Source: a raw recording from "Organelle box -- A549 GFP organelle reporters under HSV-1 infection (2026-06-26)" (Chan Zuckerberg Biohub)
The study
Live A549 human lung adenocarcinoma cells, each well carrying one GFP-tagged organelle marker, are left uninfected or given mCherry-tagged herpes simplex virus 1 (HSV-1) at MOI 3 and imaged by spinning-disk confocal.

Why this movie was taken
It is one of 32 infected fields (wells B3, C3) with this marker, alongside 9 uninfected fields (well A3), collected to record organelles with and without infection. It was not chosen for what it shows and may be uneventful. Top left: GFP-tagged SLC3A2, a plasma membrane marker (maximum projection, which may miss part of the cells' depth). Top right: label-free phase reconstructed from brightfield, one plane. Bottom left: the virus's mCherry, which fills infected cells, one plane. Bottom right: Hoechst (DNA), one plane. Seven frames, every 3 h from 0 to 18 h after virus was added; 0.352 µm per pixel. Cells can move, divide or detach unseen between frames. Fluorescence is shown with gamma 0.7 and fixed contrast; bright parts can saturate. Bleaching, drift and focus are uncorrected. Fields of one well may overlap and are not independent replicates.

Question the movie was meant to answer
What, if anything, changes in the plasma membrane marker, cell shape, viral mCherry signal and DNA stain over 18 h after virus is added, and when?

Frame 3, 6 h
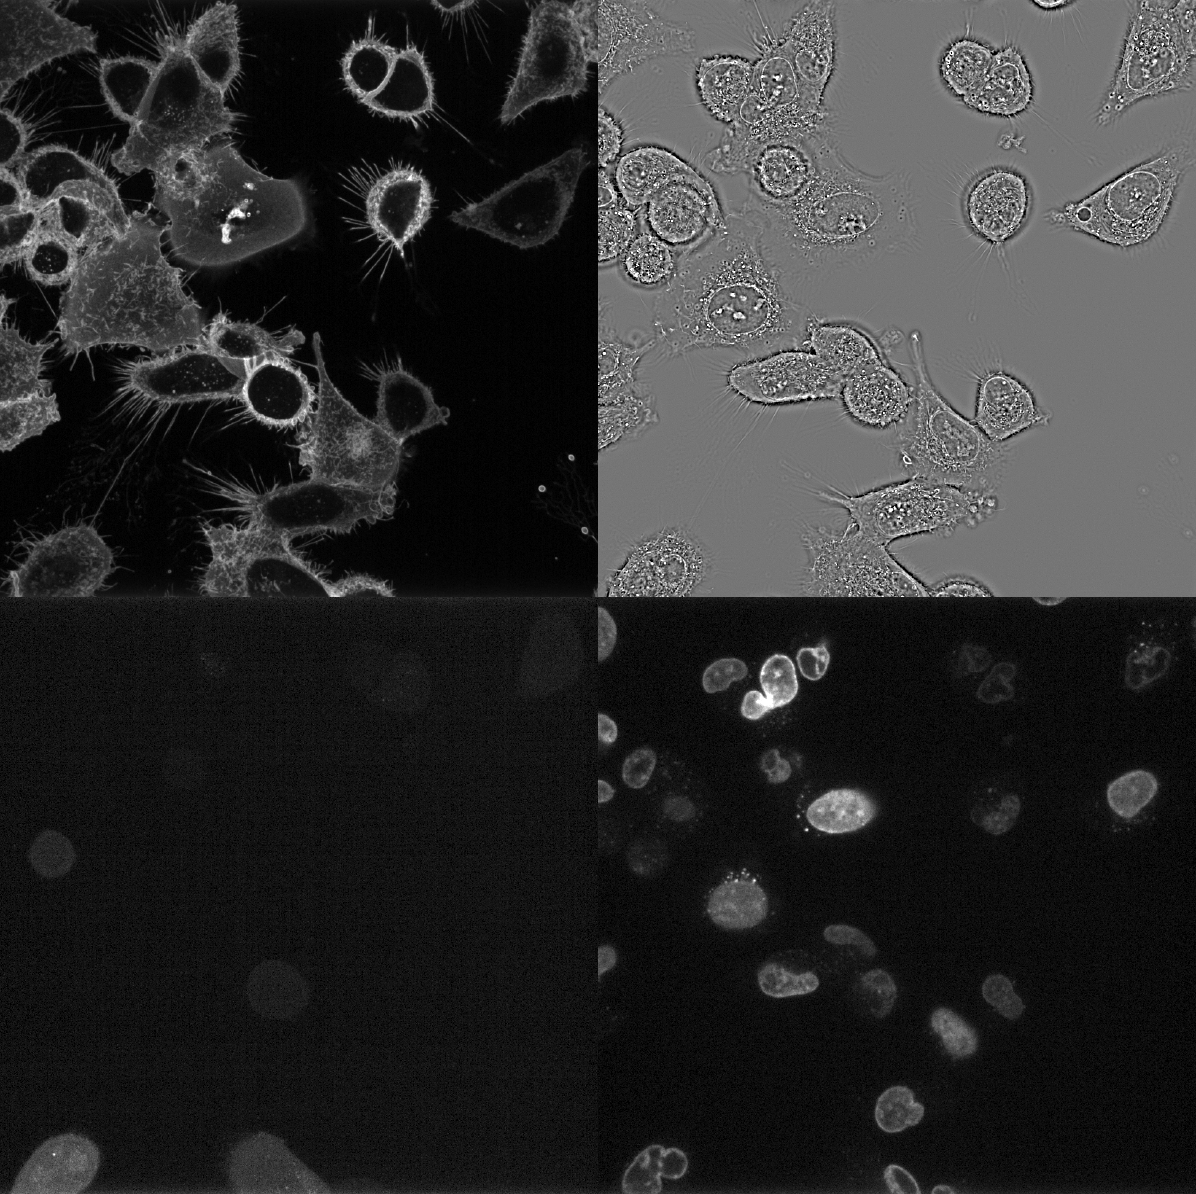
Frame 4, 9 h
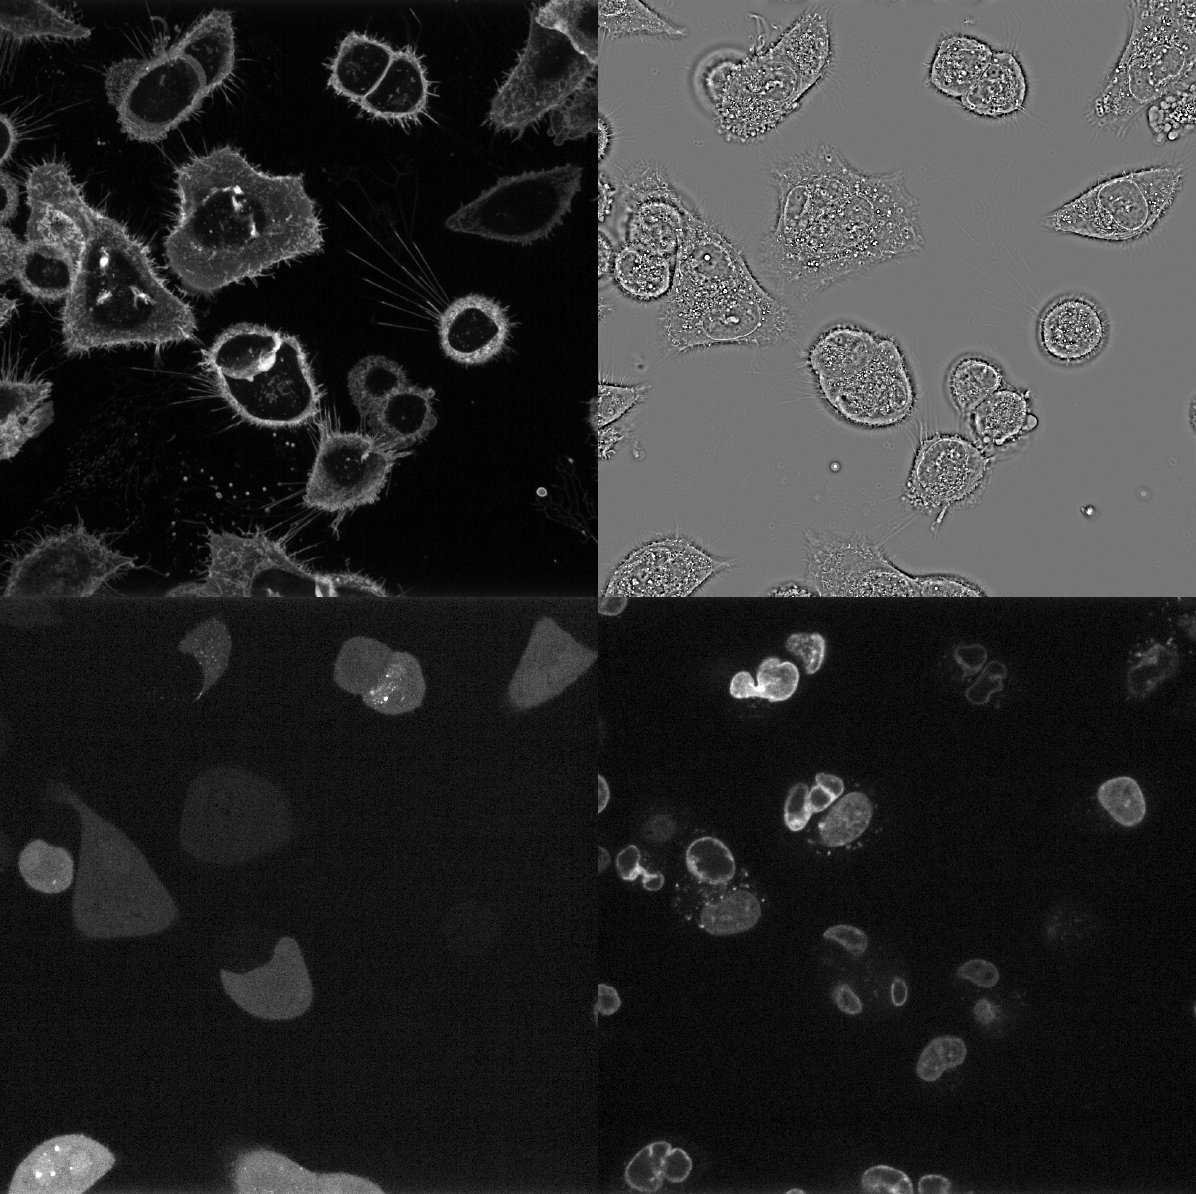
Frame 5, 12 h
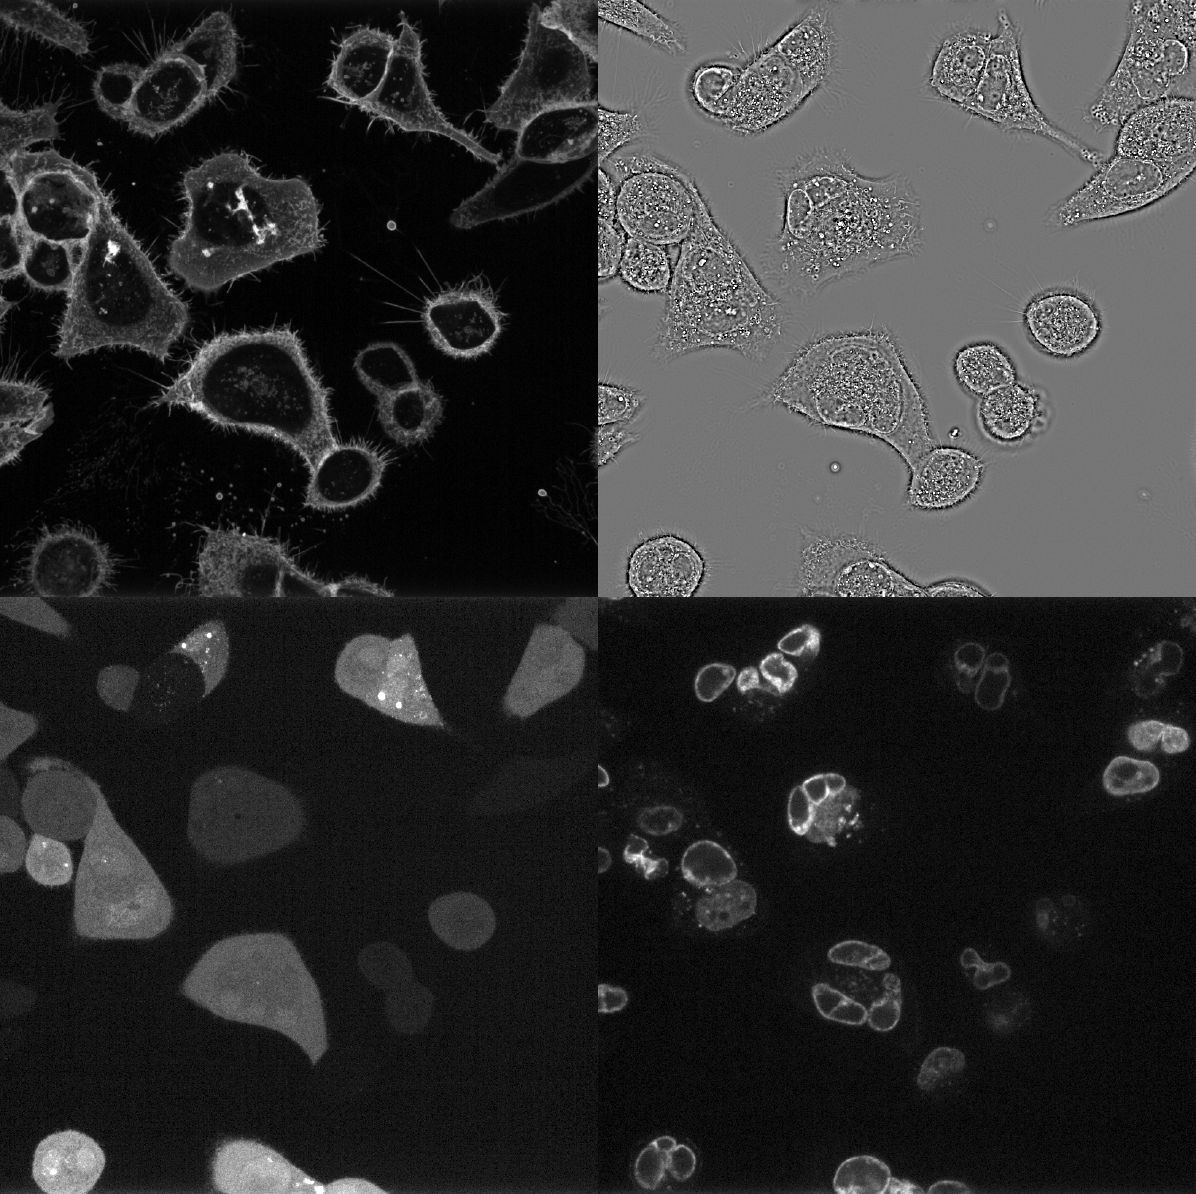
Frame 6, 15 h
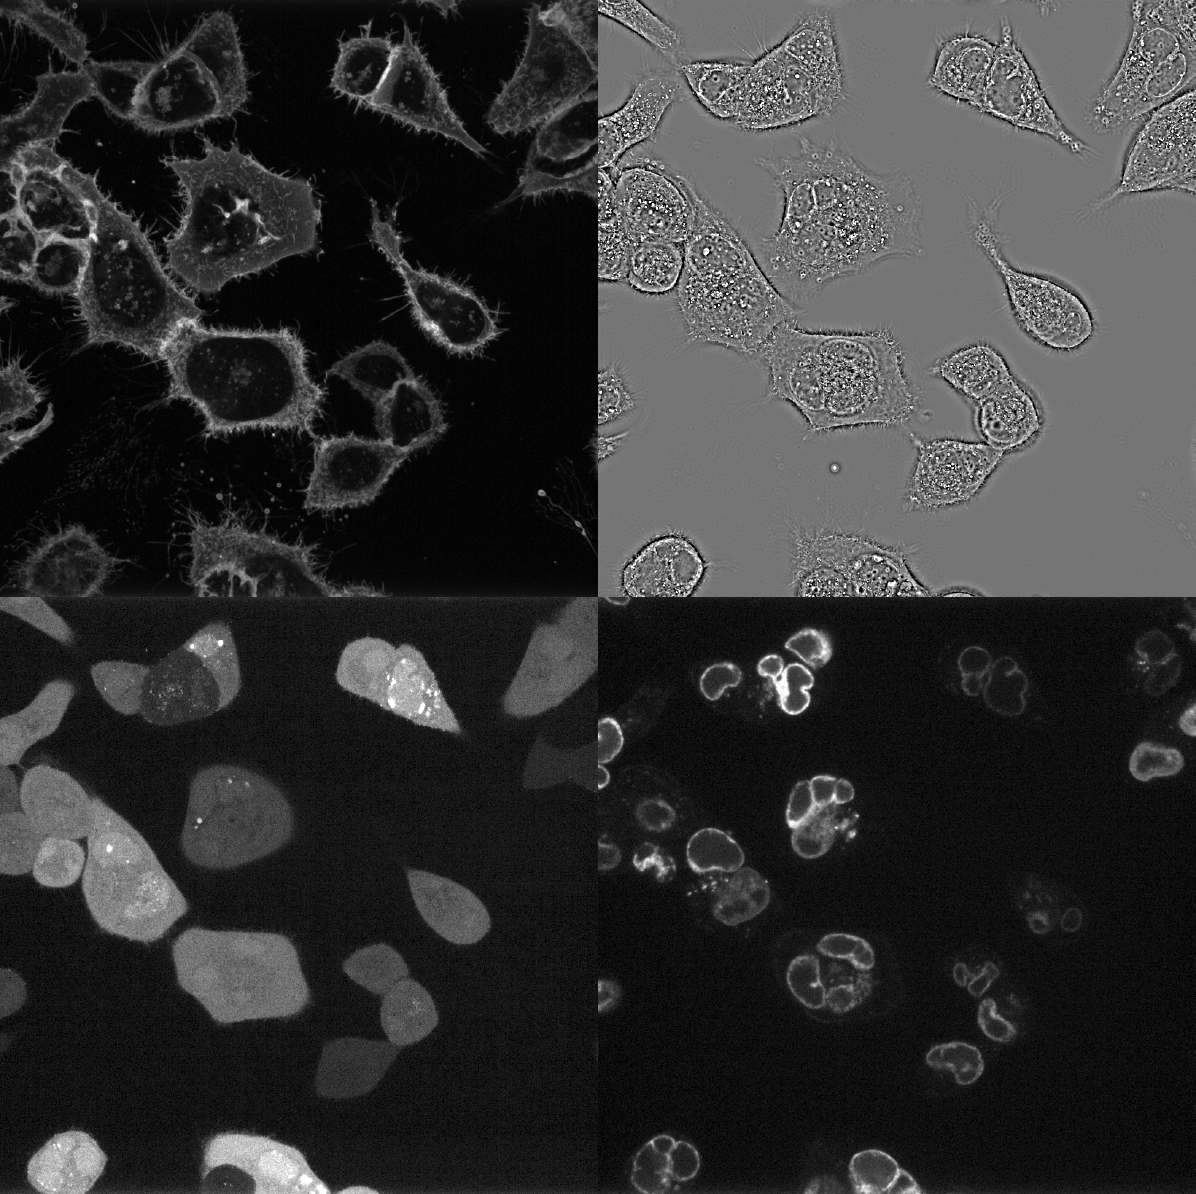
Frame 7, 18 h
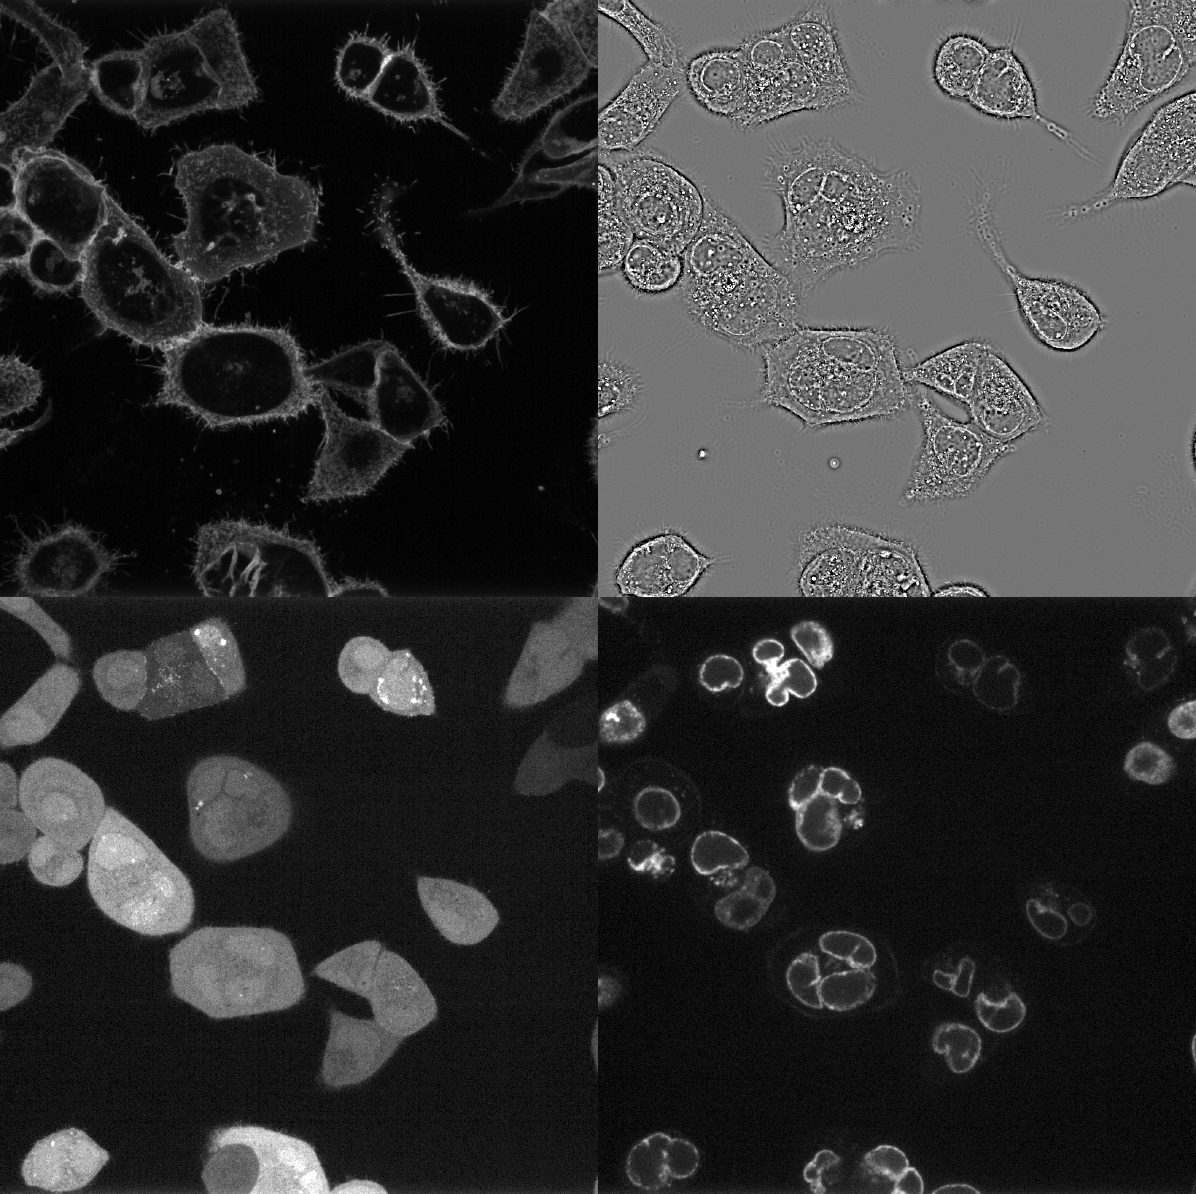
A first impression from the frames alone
Brighter infected cells repeatedly wrap around dimmer neighbours, with different outcomes. Seen: in the central island at 9 h, an mCherry-filled body curves around a dim, round cell walled off by an SLC3A2 ridge. By 12 h the ridge is gone and mCherry is even. A second mCherry crescent lies in the upper island at 9 h, and there a dimmer neighbour keeps its border to 18 h. At the lower edge, a bright cell surrounds or overlies a poorer region that later shows its own rimmed nucleus and stays separate. Inference: wrapping may be a shared intermediate. A spread infected cell envelops a rounded, lagging neighbour (partial engulfment or entosis-like contact), and the enlarged contact then either fuses or holds. The notes treat these as separate cases; the repeated geometry suggests a common route. Rounding against a flatter neighbour could also give a crescent in a single mCherry plane.

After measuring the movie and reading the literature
Curved borders between infected cells rarely precede fusion
In herpes-infected lung cells, brightly infected cells sometimes curve around dimmer neighbours, but of ten such pairs followed to 18 hours only one fused and none was swallowed, so the curve looks like ordinary pressing together of rounded cells.

The tests that this idea needs mostly came out against it, or cannot be run. If wrapping were a step to fusion, wrapped pairs should fuse more than flat ones: 1 of 10 crescents fused by 18 h and 0 of 11 flat or non-crescent borders did, too few to show a difference. If it were partial engulfment, some should close: 0 of 10 did. If it were special to infection, bowing should exceed that of uninfected cells: 14 of 51 infected and 6 of 35 uninfected measurements passed 0.15, not a clear excess. Z-stacks, finer time steps and force measurements are not in the data.

What is seen is real in two of the three named places. A549 cells given HSV-1 round up by 6-9 h and many spread again later, turning mCherry-positive at different times. In the central island at 9 h a bright cell lies round one side of a dim one with an SLC3A2 ridge between; at 12 h the ridge is gone, mCherry is nearly even and about four nuclei share an outline. Fusion is the natural inference, across a 3 h gap. The upper pair has a similar crescent at 9 and 12 h, never merges, and has a nearly straight border at 18 h. The lower-edge case is cut by the field and could be overlap. Crescents also occur in all three other infected movies, where 8 of 8 remain two cells.

One feature might have been new: the dimmer cell seemed to be the one that bulges. Counting each pair once, mCherry gives 13 dim-convex, 17 flat and 2 bright-convex of 32. But the membrane channel, measured along the same chords, gives 13 against 8, agrees only weakly (correlation 0.33) and reverses 3 of the 13. Lowering the dead zone to 0.05 and using the first time gives 13 against 5. Pairs were marked by hand, not blind, in four fields of two wells. The bias is therefore a lead.

The imaging could contribute: mCherry is one plane and SLC3A2 a maximum projection, so a tilted border lands in different places, and stacked cells can mimic a crescent. The 8-bit, gamma-adjusted display does not create the large contrasts.

The simplest account is that cells rounding at different times press on each other, and the border later relaxes or stays. The mechanism is inferred. Entosis work already describes stiffer cells pushing into softer ones, and HSV-1 fusion is known but rare in ordinary infection. No paper comes with the record. What remains is a modest, testable question about direction, best scored blind in all 32 fields with the stored 3D stacks.

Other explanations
1) Wrapping as a shared step to fusion (first reader), ~6%. For: the central island. Against: 9 of 10 crescents, including the deepest (0.45 in B_3_14, 0.39 in C_3_15), stay two cells to 18 h; with 1 of 10 against 0 of 11 a modest effect cannot be excluded.
2) Partial engulfment or entosis, ~4%. For: a round partner in some pairs. Against: 0 of 10 enclosed, no dying inner cell, dim cells gain mCherry and persist.
3) Optical section, overlap or projection, ~15% as the main cause; likely for the lower edge. For: mCherry and SLC3A2 border positions agree poorly (correlation 0.33), as tilted or overlapping borders would give; SLC3A2 folds over the dim area. Against: an SLC3A2 line follows the mCherry border in the central and upper pairs.
4) Size alone. Dim cell judged smaller: positive 4 of 7 at 9 h and 7 of 11 at 12 h; others 6 of 18 and 7 of 15. By eye, overlaps rival-free explanation, unresolved.

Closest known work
Nearest: PMC11059358 (passages opened), entosis review: stiffer, more contractile cells enter more deformable neighbours. Same: a rounder cell indents a broader one. Differs: no infection; here nothing is internalised.
PMC5505699 (passages opened): mitotic rounding drives entosis, with partial structures shown. Differs: mitosis, Cdc42 loss, completed engulfment.
PMC5962101 (passages opened): HSV-1 fusion depends on PTP1B and is rare in ordinary infection. Same: multinucleate HSV-1 cells. Differs: passages read do not treat border shape.
PMC13556964 (passages opened): review of syncytial HSV-1; passages read do not mention wrapping.
PMC9257086 (search opening only): mechanical extrusion of bacterially infected cells. Differs: bacteria and extrusion.
Left as new: only a tentative link between mCherry level and which side of a border is concave, not reproduced in the membrane channel. Ten searches (14, 15, 17, 18, 22, 23, 25, 26, 28, 30) found no report of it.

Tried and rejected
Automatic mCherry watershed: split nuclei and puncta from cells and took in raised background strips; many of its signs were negative (bright convex), but visibly from nuclei and cell-background edges, so it is not used for or against. Replaced by hand-marked endpoints with half-level crossing, which finds the visible crescents but misread C_3_15 (580,360) at 9 h and C_3_8 (215,520) at 12 h; both are left in the counts. The earlier sign tests of a check (p=0.012, 0.004) repeated pairs and are replaced by the unique-pair test of a check. A claim of a firm dim-into-bright rule was dropped after the SLC3A2 test failed to support it; that test takes the brightest ridge in a maximum projection and can pick a neighbouring fold, so it is weak evidence either way. A seeming fusion of the C_3_15 right-hand pair at 15 h was rejected: both nuclei were already in the dim cell at 9 h.

